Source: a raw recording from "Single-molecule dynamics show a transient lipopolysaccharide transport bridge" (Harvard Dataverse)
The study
The authors fluorescently label one subunit of the LPS transport machine (LptA, B, C, D or E) in bacteria, inferred to be live Escherichia coli, and film single molecules by TIRF, which lights only the cell side next to the coverslip. These proteins carry LPS from inner to outer membrane.

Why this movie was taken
It is one of many recordings in an arabinose series (labels 0, 1, 5, 15, 30). Cells carry arabinose-inducible LptC(G153R), a mutant with disrupted LptA binding; here the label is 1 (concentration unknown). Yellow to white: labelled LptC, the inner-membrane-anchored subunit; dye, tag and which LptC copy is labelled are not stated. Blue: cell bodies from one inverted phase-contrast still taken about 28 s earlier, repeated in every frame and possibly offset. No stimulus during filming. 150 frames, 0.10 s apart, 0 to 15.2 s, the start of a 51 s recording; a spot-rich 30.7 µm crop, 0.080 µm per pixel. Smoothed, static background subtracted, fixed contrast, brightest objects saturated; no bleach or drift correction. Spots can vanish by bleaching, blinking or leaving the lit zone; some may be dye on glass. Brightness and spot counts cannot be compared between movies.

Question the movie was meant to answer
How do labelled LptC molecules behave over time when LptC(G153R) is induced at this dose?

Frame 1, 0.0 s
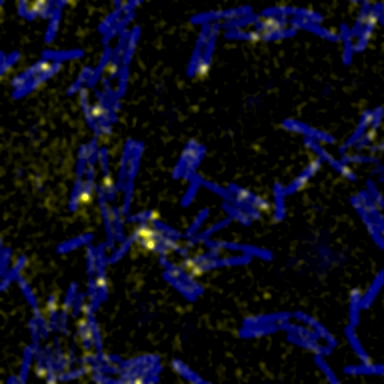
These bacteria build LPS at the inner membrane and must carry it across the periplasm to the cell surface. In E. coli, LptB2FG uses ATP to extract LPS and pass it through LptC, which is anchored in the inner membrane by a single helix, then along periplasmic LptA to LptD/E in the outer membrane. Matching jellyroll domains of LptC, LptA and LptD join end to end as a bridge. A bridged LptC should be held nearly still by its outer-membrane partner, while an unbridged one should diffuse in the inner membrane. LptC(G153R) binds LptA poorly, so it could compete for LptB2FG and yield complexes that cannot complete a bridge; the movie probes how long labelled LptC stays put or moves at this induction level.

At the start, labelled LptC appears as sparse compact foci on some rods, several of them crowded in the central cell cluster, while many cells show none. The brightest may hold several molecules. Fainter haze along other rods could be LptC moving during the exposure, out-of-focus label or cell background. One frame cannot separate bridged from free LptC, and faint speckle between cells is mostly background, with perhaps some dye on glass.

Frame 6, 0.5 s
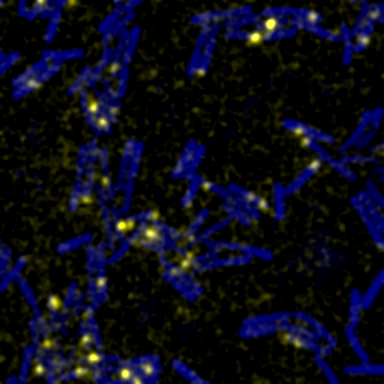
Labelled LptC already shows two behaviours within half a second: some molecules hold position while others shift or disappear from one 0.1 s exposure to the next. A focus in the narrow cell below the central cluster stays within about one spot width throughout, and two neighbours in the upper cell chain stay put while brightening. This fits LptC held by a bridge to the outer membrane, although half a second is too short to exclude slow diffusion, confinement at a pole or stuck dye.

Elsewhere the pattern turns over quickly. In the upper-left cell pair, one focus is lost by 0.2 s and another then appears farther along the cells; in the central cluster, foci regroup from frame to frame. Such changes probably include unbridged LptC diffusing in the inner membrane, but bleaching, blinking and movement around the cell out of the lit zone could look the same, and crowded foci cannot be linked reliably. Neither behaviour yet identifies LptC(G153R)'s contribution.

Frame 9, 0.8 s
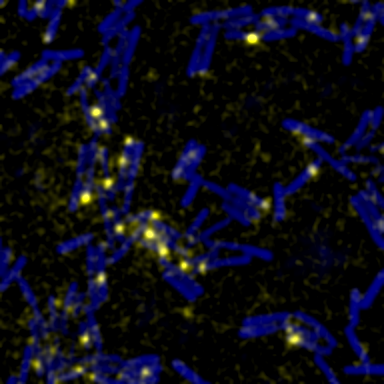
Labelled LptC keeps both behaviours, and some molecules that held still are now lost while others appear. The focus in the narrow cell below the central cluster still stays within about a spot width at 0.8 s, prolonging the hold expected of a bridged LptC. Of the two steady neighbours in the upper chain, one remains but the other drops to haze between 0.7 and 0.8 s. So abrupt a loss could be bleaching, blinking or release, so it does not measure how long a bridge lasts.

In the upright cell pair above the central cluster, faint streaked signal at 0.6 s becomes compact foci at one pole and along a cell by 0.7 s, and these persist at 0.8 s. New synthesis is too slow to explain this; LptC more likely diffused into the lit zone and then slowed, perhaps by capture into a bridge. Dye recovery or arrival of a different molecule remains possible, and two frames cannot establish binding.

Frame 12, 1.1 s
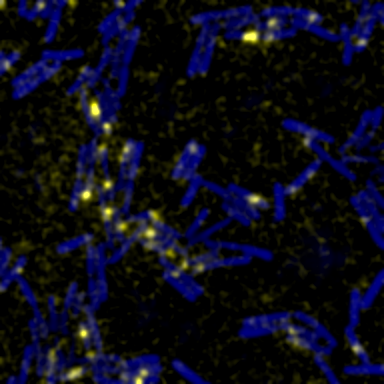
Labelled LptC keeps exchanging between compact foci and diffuse signal, and the hold followed from the start ends here. In the narrow cell below the central cluster, the focus dims at 0.9 s and is gone at 1.0 and 1.1 s, after about 0.9 s at one site. Release, bleaching or blinking could end it, so this is not a bridge lifetime.

The possible captures noted at 0.7 to 0.8 s do not last either. In the upright cell pair above the cluster, both foci are visible at 0.9 s, but by 1.1 s they have given way to smeared signal along the cell, favouring LptC that paused briefly. A focus in the adjacent cell instead stays within about a spot width throughout, as expected of a bridged molecule.

On the oblique rod to the right, a focus dims near one end as another appears about 2 µm away, between 0.9 and 1.0 s. A helix-anchored membrane protein should not diffuse that far in 0.1 s, so these are probably different molecules. In the thin cell between the upright pairs, a focus fades at 1.0 s and returns at the same place, which suggests blinking: a disappearance need not mean release.

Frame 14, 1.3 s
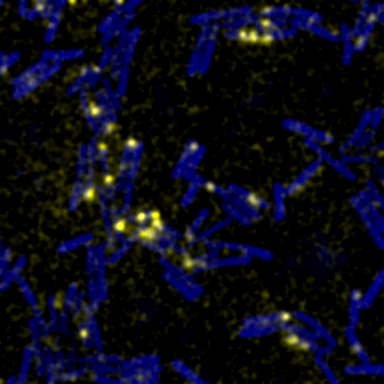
Labelled LptC is still exchanging between held and mobile states, and crowded foci now come apart. In the upper chain, the brightest focus is already drawn out along the cell at 1.1 and 1.2 s, and becomes two about 0.8 µm apart at 1.3 s, next to another that appeared at 1.2 s. This supports the idea that the brightest foci hold several molecules, probably unbridged neighbours drifting apart, although blinking among close molecules could mimic it. The central cluster also resolves into more foci, but these cannot be linked.

In the upright pair above the cluster, smeared signal condenses again near the pole by 1.2 s and is still near the pole at 1.3 s, about half a micrometre along. LptC probably roams this cell and pauses repeatedly, but polar confinement or a new arrival could look the same.

Several foci in the lowest cells vanish together by 1.2 s; bleaching, blinking or movement cannot be separated. In the narrow cell below the cluster the earlier hold has not resumed. The compact focus still visible at 1.3 s lies about 4 µm away, in another thin cell lower down, and stays within about a spot width there from 1.1 to 1.3 s.

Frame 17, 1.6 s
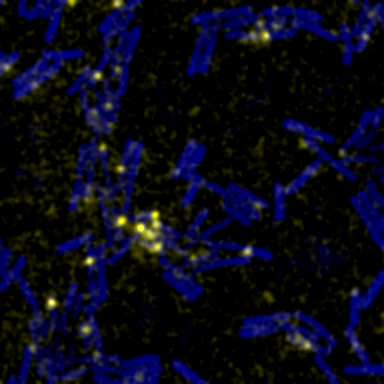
Labelled LptC keeps switching between held and mobile behaviour, and several longer pauses end here. In the upright pair above the cluster, the polar focus survives to 1.4 s and is gone at 1.5 s. A second focus farther along was already faintly visible at 1.4 s and brightens in place by 1.6 s, so it is probably a different molecule rather than the polar one relocating. In the thin cell beside it, one focus stays put throughout while its neighbour vanishes at 1.5 s, perhaps by bleaching, blinking or release.

Near the lower end of the left upright cells, LptC shifts about half a micrometre over 0.2 s while dimming to haze, as expected of an unbridged molecule diffusing in the inner membrane.

A compact spot between cells also sits still at 1.4 and 1.5 s, then disappears. It is probably dye on the glass, so brief immobility alone cannot prove a bridge.

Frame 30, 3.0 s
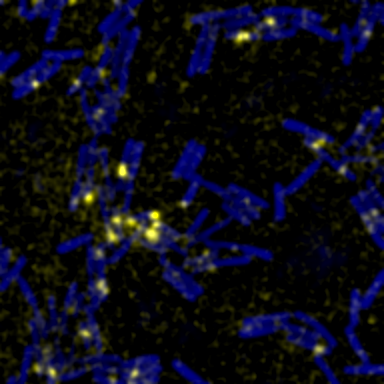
Over this longer stretch, a subset of labelled LptC remains held for a second or more while the rest keeps turning over. In the right upright pair above the central cluster, one focus stays within about a spot width from 1.6 to 3.0 s; such confinement is hard to reconcile with free diffusion and fits a bridge to the outer membrane. It brightens, then elongates by 2.8 s, so another LptC probably arrived beside it. In the upper chain, a newly bright focus likewise holds from 2.0 to 3.0 s.

The cluster's top focus dims at 2.0 s and returns in place, while one in the left upright cells fades by 2.8 s and reappears nearby at 3.0 s. Blinking or recapture of different molecules could explain both, so gaps need not mark bridge release.

Below the cluster, a focus is lost by 1.8 s as another appears about 2 µm away. That is probably a different molecule, and it then stays nearly still to 3.0 s. G153R's contribution remains unresolved.

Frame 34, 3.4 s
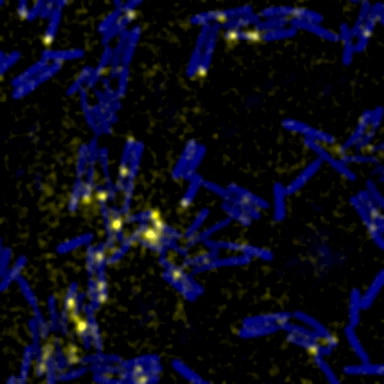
Labelled LptC shows long holds ending or weakening while other molecules become confined. In the right upright pair above the central cluster, the bridge-like focus keeps its position to 3.4 s, about 1.8 s in all, but dims sharply in the last exposure. Loss of one of two co-localised molecules, by bleaching or blinking, would explain that without release.

In the upper chain, the focus held since 2.0 s stays to 3.2 s, then gives way to two flanking foci over a micrometre apart by 3.4 s. Some LptC there has probably moved away by diffusion, although exchange of emitters is possible.

Below the cluster, one elongated focus resolves by 3.2 s into two, which then barely move, suggesting separately held neighbours. In the left upright cells, a focus fades by 3.2 s and returns nearby, again consistent with blinking. Several bright foci appear abruptly at 3.2 s in the lower-left thin cells, too fast for synthesis; arrival or dye recovery is likelier.

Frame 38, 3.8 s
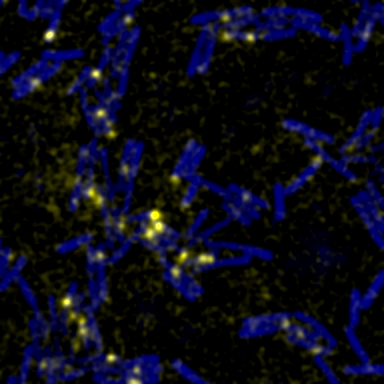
Labelled LptC again shows both states, and the mobile one is easier to see here. Where the upright cells meet the central cluster, a bright focus elongates at 3.5 s, becomes two weaker ones about 1 µm apart by 3.6 s, and is nearly gone at 3.8 s. Co-localised, unbridged molecules diffusing apart would look like this, though exchange of emitters could too. In the left upright cells, two foci that were separate at 3.5 s lie closer together by 3.7 s.

Within the cluster, three foci keep their positions while their relative brightness changes, as expected of held LptC on blinking or bleaching dyes. The long-held focus in the right upright pair stays faintly in place, weakly supporting loss of a second emitter over release.

The two foci on the cell column below and left of the cluster merge, then fade to haze, so earlier stillness there did not mean stable bridging. New foci in the upper-left group and beside the cluster probably mark arrivals or dye recovery.

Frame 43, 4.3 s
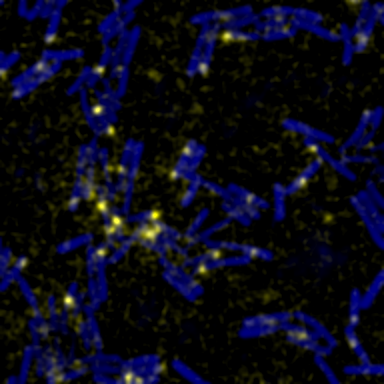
Labelled LptC again holds place at some sites while groups nearby disperse. The top focus of the central cluster stays within about a spot width throughout, as a bridge to the outer membrane would require, while a neighbour vanishes by 3.9 s and the one below alternates between compact focus and haze. The long-followed focus in the right upright pair falls to background at 3.9 s and is at most faint until 4.2 s, so its hold is interrupted by blinking, bleaching or release. The foci beside the cluster persist to 3.9 s, then weaken and regroup by 4.3 s, probably unbridged LptC diffusing mixed with bleaching or blinking.

In the left upright cells, the lower of two adjacent foci barely moves until 4.1 s, then shifts over half a micrometre by 4.3 s as its partner fades. Release followed by inner-membrane diffusion could explain this, as could emitter exchange. Two foci nearby appear abruptly at 4.2 s and remain, likelier arrivals or dye recovery than synthesis.

Near the top of the cell column below and left of the cluster, a separate compact focus, present since before this interval, dims at 4.1 s and recovers in place. This looks like a held molecule blinking. It lies almost 3 µm from the two foci that merged and faded lower on the column, and those do not return here.

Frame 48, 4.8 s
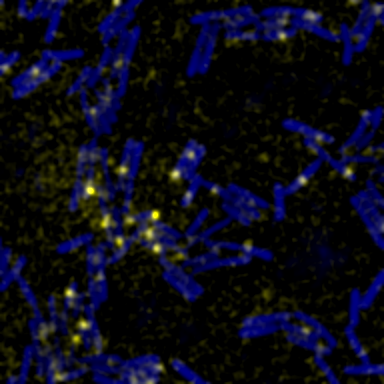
Labelled LptC moves farther here than at any earlier point that could be followed. In the left upright cells, the focus that began to shift at 4.1 s advances toward the cluster in successive exposures, over 1 µm in all between 4.3 and 4.8 s, and is drawn out along the cell at 4.7 s. Steps of a few tenths of a micrometre per 0.1 s are what an unbridged molecule diffusing in the inner membrane would take, although emitters cannot be identified individually. Just beside it, foci resolve into about five at 4.5 s and are largely lost or regrouped by 4.7 s, probably diffusion mixed with dye blinking.

Labelled LptC at the cluster's top site keeps its position to 4.8 s. It dims at 4.4 s and recovers in place, as a bridged LptC on a blinking dye would, although a partner emitter could explain the change. The site in the right upright pair brightens again from 4.4 s, within about 0.3 µm of its old position. Because its signal had dropped to background, this could be a held molecule blinking or a second capture at the same place.

On the cell column below, the focus near its top is lost by 4.6 s, so its hold was finite or its dye failed. In the short cell pair to the right, one bright focus dims at 4.8 s as another, already faint about 2 µm away, brightens; these are probably separate molecules.

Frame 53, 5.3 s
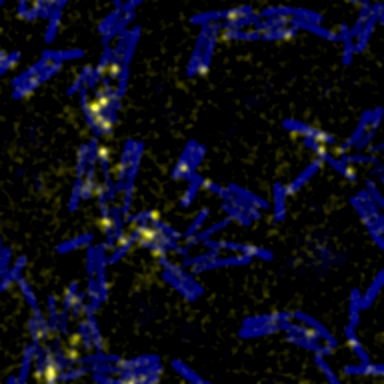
Labelled LptC that was moving toward the cluster now comes to rest. The focus that travelled down from the left upright cells reaches their junction with the cluster, brightens at 4.9 s and stays within about a spot width to 5.3 s. Movement followed by a stop is what capture of a diffusing molecule into a bridge would look like, though a cell end or a different molecule lighting up there could too.

In the right upright pair, the focus first followed from 1.6 s keeps its place, dims by 5.2 s and is only haze at 5.3 s. This second stay lasted about 1 s and followed a near-dark gap, so the 3.6 s overall may be one blinking held molecule or two captures at one site. Release, bleaching or blinking could explain the loss.

The cluster's top LptC dims at 5.0 s and again recovers in place. The bright focus higher in the left upright cells instead fades to haze by 5.0 s, from dye loss or LptC becoming mobile.

In the cell group above the upright cells, one main focus gives way to a crowded group by 5.3 s. A focus also appears atop the thin cell at 5.1 s and remains. Arrivals or dye recovery are likelier than synthesis.

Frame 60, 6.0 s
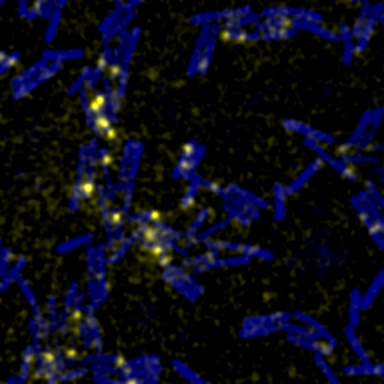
Labelled LptC remains held at the cluster's top site while several neighbouring molecules become mobile or are lost. That focus stays within about a spot width to 6.0 s, dimming slightly near 5.7 s, extending its bridge-like hold.

Where the left upright cells meet the cluster, the focus I called probably held is gone by 5.5 s. Another appears almost 1 µm away by 5.8 s and then stays put; recapture after diffusion or a different LptC could explain this. Higher in those cells, haze gives way to a bright, steady focus by 5.9 s. LptC may have slowed or been captured there, although dye recovery could look similar.

The focus atop the thin cell wanders by up to half a micrometre, weakens at 5.7 s, is lost at 5.8 s and is about 0.5 µm along the cell by 6.0 s. That is close to one spot width, so slow diffusion near the cell end and blinking of a loosely confined molecule are both possible.

In the crossed rods to the right, two foci crowd together, smear by 5.5 s and then fade, probably through inner-membrane diffusion combined with dye loss.

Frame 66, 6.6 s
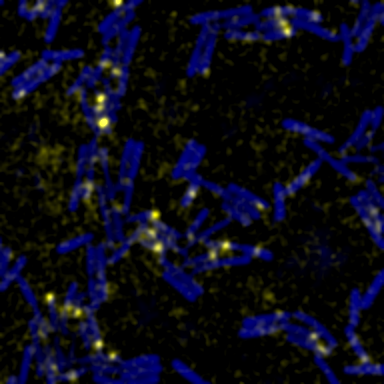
Labelled LptC shows contrasting ends to its holds here. In the left upright cells, the focus that settled by 5.9 s stays within about a spot width until 6.3 s, then drops to faint haze in one exposure. So abrupt a loss suggests bleaching or blinking, though release into fast diffusion could also leave haze. Where these cells meet the cluster, LptC instead leaves gradually: still at 6.1 s, its focus dims and shifts about 0.7 µm by 6.5 s. This is more like an unbridged molecule diffusing in the inner membrane, although exchange of emitters remains possible.

The cluster's top LptC dims at 6.1 s and recovers in place, and a lower focus in the cluster also holds throughout, both consistent with bridging. In the cell group above the upright cells, dispersed foci give way to one bright, steady focus from 6.4 s, perhaps by capture or by crowding of several molecules. A site in the lower-left thin cells brightens at 6.3 s and again at 6.6 s, probably blinking.

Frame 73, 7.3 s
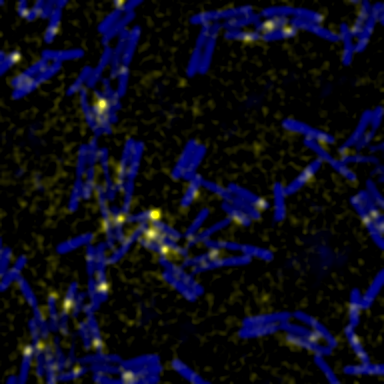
Labelled LptC at the cluster's top site stays bound-like, within a spot width to 7.3 s, while other holds end. In the cell group above the upright cells, the bright focus that had been steady keeps its place but dims from 6.9 s, shifts slightly and is haze by 7.3 s. Its neighbour, about 1.4 µm away at 6.8 s, meanwhile stays bright and nearly still to 7.3 s. A decline over several exposures fits crowded molecules bleaching or dispersing better than one bridge releasing, and the neighbour shows that it is local to one site.

In the cluster, the lower focus that seemed held gives way to haze by 6.8 s, and a compact focus appears about 0.6 µm away by 7.2 s. LptC there probably diffused and paused again, or a different molecule arrived, so its earlier stillness is weaker evidence of bridging.

Where the upright cells meet the cluster, LptC appears at 6.8 s, stays put to 7.2 s, then shifts nearly half a micrometre, suggesting a transient hold. On the cell column below, a faint focus from 6.7 s brightens almost in place, perhaps through dye recovery or a second molecule's arrival.

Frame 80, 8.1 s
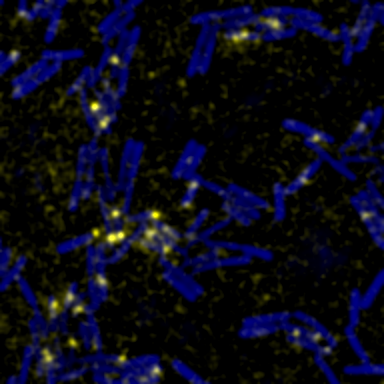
Labelled LptC now becomes briefly confined where the left upright cells meet the cluster, but the confinement is uneven. Three foci resolve there by 7.5 s and are still present at 8.1 s. From 7.8 s the lowest barely moves, while the left one holds for about 0.1 s, smears at 8.0 s and comes to rest beside it by 8.1 s, about 0.6 µm away. Unbridged LptC diffusing past a held molecule would look like this, though exchange of emitters could too.

The cluster's top LptC keeps its site to 8.1 s despite changes in brightness, extending its bridge-like hold. On the cell column below, LptC held since 6.7 s dims abruptly at 7.9 s, and the remaining haze shifts slightly, suggesting release or dye loss beside a mobile molecule.

In the group above the upright cells, the neighbour that outlasted the faded focus shifts nearly half a micrometre at 7.4 s, dims by 7.5 s and recovers at its new place from 7.7 s. A second focus returns at 7.7 s almost where the first had faded. Blinking or recapture at the same places would explain both better than two unrelated arrivals.

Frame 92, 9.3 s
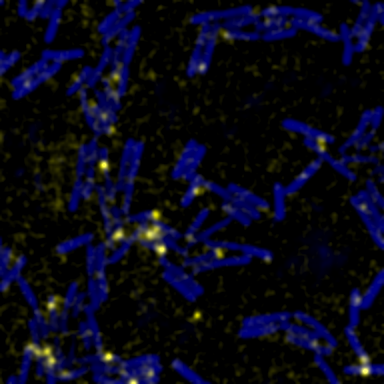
Labelled LptC probably moves and then pauses on the cell column below the cluster. Its focus splits into two faint ones at 8.3 s and is not resolved at 8.4 s. From 8.5 s a focus lies progressively farther down, settling about 0.9 µm below the 8.1 s position by 8.7 to 8.8 s; it then stays within about a spot width to 9.1 s and is gone by 9.3 s. Unbridged LptC diffusing in the inner membrane and then briefly captured would do this, but a faint second focus stays behind higher up, so emitter exchange is a real alternative.

Where the upright cells meet the cluster, one LptC focus holds from 8.1 to 9.1 s, then dims, while its neighbour is lost at 8.4 s, returns faintly almost in place at 8.6 s and is bright by 8.9 s, probably by blinking. The cluster's top LptC keeps its site to 9.3 s, while a partner beside it, present at 8.3 and 8.5 s, moves off and is lost. In the upper chain, a focus dims at 8.7 s and recovers at the same site by 8.9 s, again likely blinking.

A spot between cells at 9.3 s is probably dye on glass.

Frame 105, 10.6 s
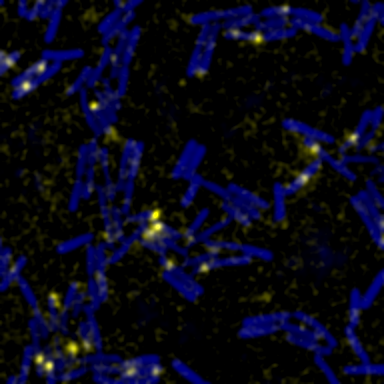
Labelled LptC shows short holds ending alongside the persistent one. The cluster's top molecule keeps its site to 10.6 s, dimming near 10.0 s and recovering, and a close neighbour stays within about a spot width from 9.5 s; both fit bridging to the outer membrane.

Where the upright cells meet the cluster, LptC is lost by 9.5 s, then returns almost in place at 10.2 to 10.4 s before vanishing again. Blinking, or repeated capture at one site, would do this.

On the cell column below, two foci hold briefly: the upper fades by 10.4 s, while the lower, nearly still from 10.0 s, brightens and is only haze along the cell at 10.6 s. Release into diffusion or dye loss could explain that. The bright focus on the thin cell also holds to 9.7 s, then is gone by 10.0 s. In the upper-left pair, LptC appears at 10.0 s and stays, more likely by arrival or dye recovery than synthesis.

The spot between cells sits still at 9.5 s, then vanishes, again resembling dye on glass.

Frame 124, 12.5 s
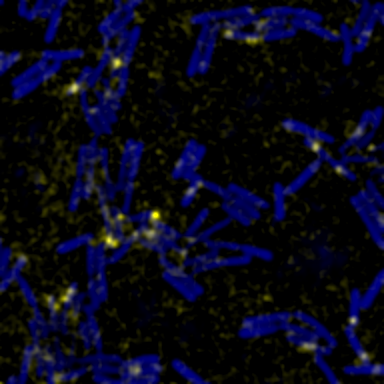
Labelled LptC holds for about a second at several sites and then disperses, while the cluster's top molecule stays. In the lower-left thin cells, one focus keeps its site from 10.9 s, a second settles about 1.3 µm away by 11.6 s, and both are still there at 12.2 s. By 12.5 s weak, smeared signal replaces them, probably released LptC diffusing in the inner membrane, perhaps with dye loss.

In the isolated cell pair above the cluster's right side, LptC brightens almost in place by 11.6 s, then fades to haze by 12.5 s. Loss of several co-localised dyes or release could explain that.

The cluster's top LptC remains bridge-like to 12.5 s, dimming and recovering. Its neighbour is lost by 10.9 s, and another signal beside it at 12.2 s is equally brief. In the group above the upright cells, a focus is lost at 10.9 s and returns in place by 11.2 s, suggesting blinking or recapture. Where the upright cells meet the cluster, newly bright LptC holds from 12.2 s.

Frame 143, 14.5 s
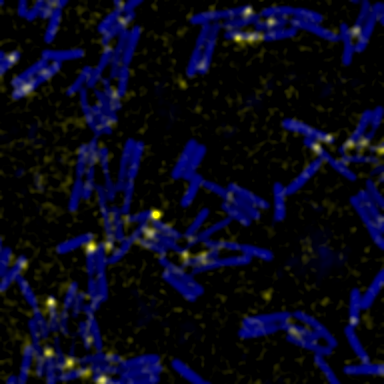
Labelled LptC at the cluster's top site outlasts every other hold that can be followed. It dims at 13.9 s and recovers in place; it has been detectable in every exposure since 0.0 s, staying well within a spot width over 14.5 s. A bridge to the outer membrane would fit, but so long a stay with repeated recovery may mean refreshment by several molecules, an aggregate or stuck dye, so it is not a typical bridge lifetime.

At the top of the cell column just left of the cluster, LptC is clear at 13.2 s, is missing from 13.4 to 14.2 s, then returns at the same place from 14.3 to 14.5 s. Blinking or repeated capture at that pole would do this.

Other holds are short. A focus at the cluster's lower edge stays put from 12.9 to 13.5 s and is lost by 13.9 s. In the lower-left thin cells, crowded foci at 12.9 s disperse by 13.5 s, probably by diffusion with dye loss. A focus bright there from 14.2 s moves less than 0.2 µm to 14.4 s and about 0.4 µm in the last exposure alone, less than a spot width, so it cannot be called either bridged or free.

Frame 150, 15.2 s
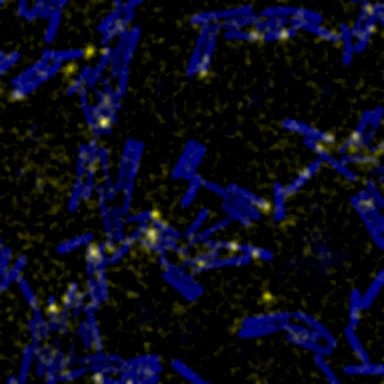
Labelled LptC shows a polar pause turning into movement, while the cluster's top molecule keeps its site. At the upper pole of the cell column just left of the cluster, LptC fades at 14.6 to 14.7 s and returns by 14.9 s. It then lies about half a micrometre farther along the cell by 15.1 s and spreads at 15.2 s. This weakens my reading of one fixed site there: LptC probably lingers at the pole unbridged and diffuses away, though emitter exchange is possible.

The cluster's top LptC dims at 15.0 s, recovers, and dims again in place. In the upper chain, crowded foci give way to one bright focus by 14.9 s, and a second appears about 2 µm away at 15.1 s, probably a different molecule. In the isolated cell group above the cluster's right side, LptC holds near one edge from 14.9 s, but 0.3 s cannot establish bridging.

Held and mobile LptC thus coexist to the end, with G153R's contribution unresolved.

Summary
LptC, anchored in the inner membrane, passes LPS from LptB2FG to periplasmic LptA and on to LptD/E in the outer membrane. Bridged LptC should be nearly immobile, while unbridged LptC should diffuse. Both behaviours appeared within 0.5 s and persisted to 15.2 s. Bright foci fell by about a third, from roughly 20 to 13 per exposure, as gradual bleaching would cause.

Many foci held position for a fraction of a second to about a second. One site in the right upright pair was occupied from 1.6 s until it faded at 3.4–3.8 s, was near dark at 3.9–4.1 s, and was occupied again to about 5.2 s. The central cluster's top site was occupied in every exposure from 0.0 to 15.2 s, dimming and recovering in place.

Elsewhere LptC appeared mobile. The clearest run was in the left upright cells, where a focus advanced about 2 µm from 4.1 to 4.9 s in small steps, then stayed at one place to 5.3 s. Foci separated at 3.5–3.6 s, and LptC at a pole moved along the cell by 15.1 s. These changes fit diffusion and temporary capture, mixed with bleaching, blinking and emitter exchange. All are too fast for new synthesis.

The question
At this dose, labelled LptC shows mixed behaviour: mostly short-lived or shifting foci, with a minority held for seconds. Holding is clearest at 1.6–3.4 s in the right upright pair and at the cluster's top site (0.0–15.2 s); movement is clearest at 4.1–4.9 s, with weaker cases at 3.5–3.6, 8.3–8.8 and 14.9–15.1 s.

The movie answers partly. It shows that held LptC remains possible, but cannot prove bridging, measure bridge lifetime or attribute mobility to G153R. The labelled copy is unknown, foci are crowded and dyes may blink. A recording without arabinose also contains both long-held and moving foci, and same-dose recordings differ widely, so the mixture alone is not a signature of the mutant. A faint spot off the cells, at the same place at 0.0 and 15.2 s, shows that immobility alone is not evidence of a bridge; a second recording at this dose has a bright one that also stays for the whole 15.2 s.

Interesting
1. The cluster's top site outlasts the other followed holds. It could be a very stable bridge, repeated capture at one site, an aggregate or stuck dye. A hazier site in the cluster's core is also occupied in most exposures, so this crowded spot may simply collect label. Persistence is clear; its cause is not. Sparse two-colour labelling of LptC and LptD, with bleaching-step counts and cell-free controls, would help.

2. LptC reappears near some cell ends, including the lower end of the upper chain's side cells (intermittently throughout) and the pole beside the cluster (9.7–10.2 and 13.0–15.2 s). Poles could favour capture, or merely confine diffusing molecules or project curved membrane. I have low confidence in true polar preference. Tracks could be compared with simulated diffusion in rods and with an unrelated single-helix membrane protein.

3. Some cells repeatedly show many foci while neighbours show few. Uneven expression, labelling or coverslip contact could explain this; the native arabinose system switches on at variable times between cells at subsaturating doses (PMC3935871). I am moderately confident in the difference, not its cause. A separate arabinose reporter and a uniform membrane dye, scored per cell, would separate these.

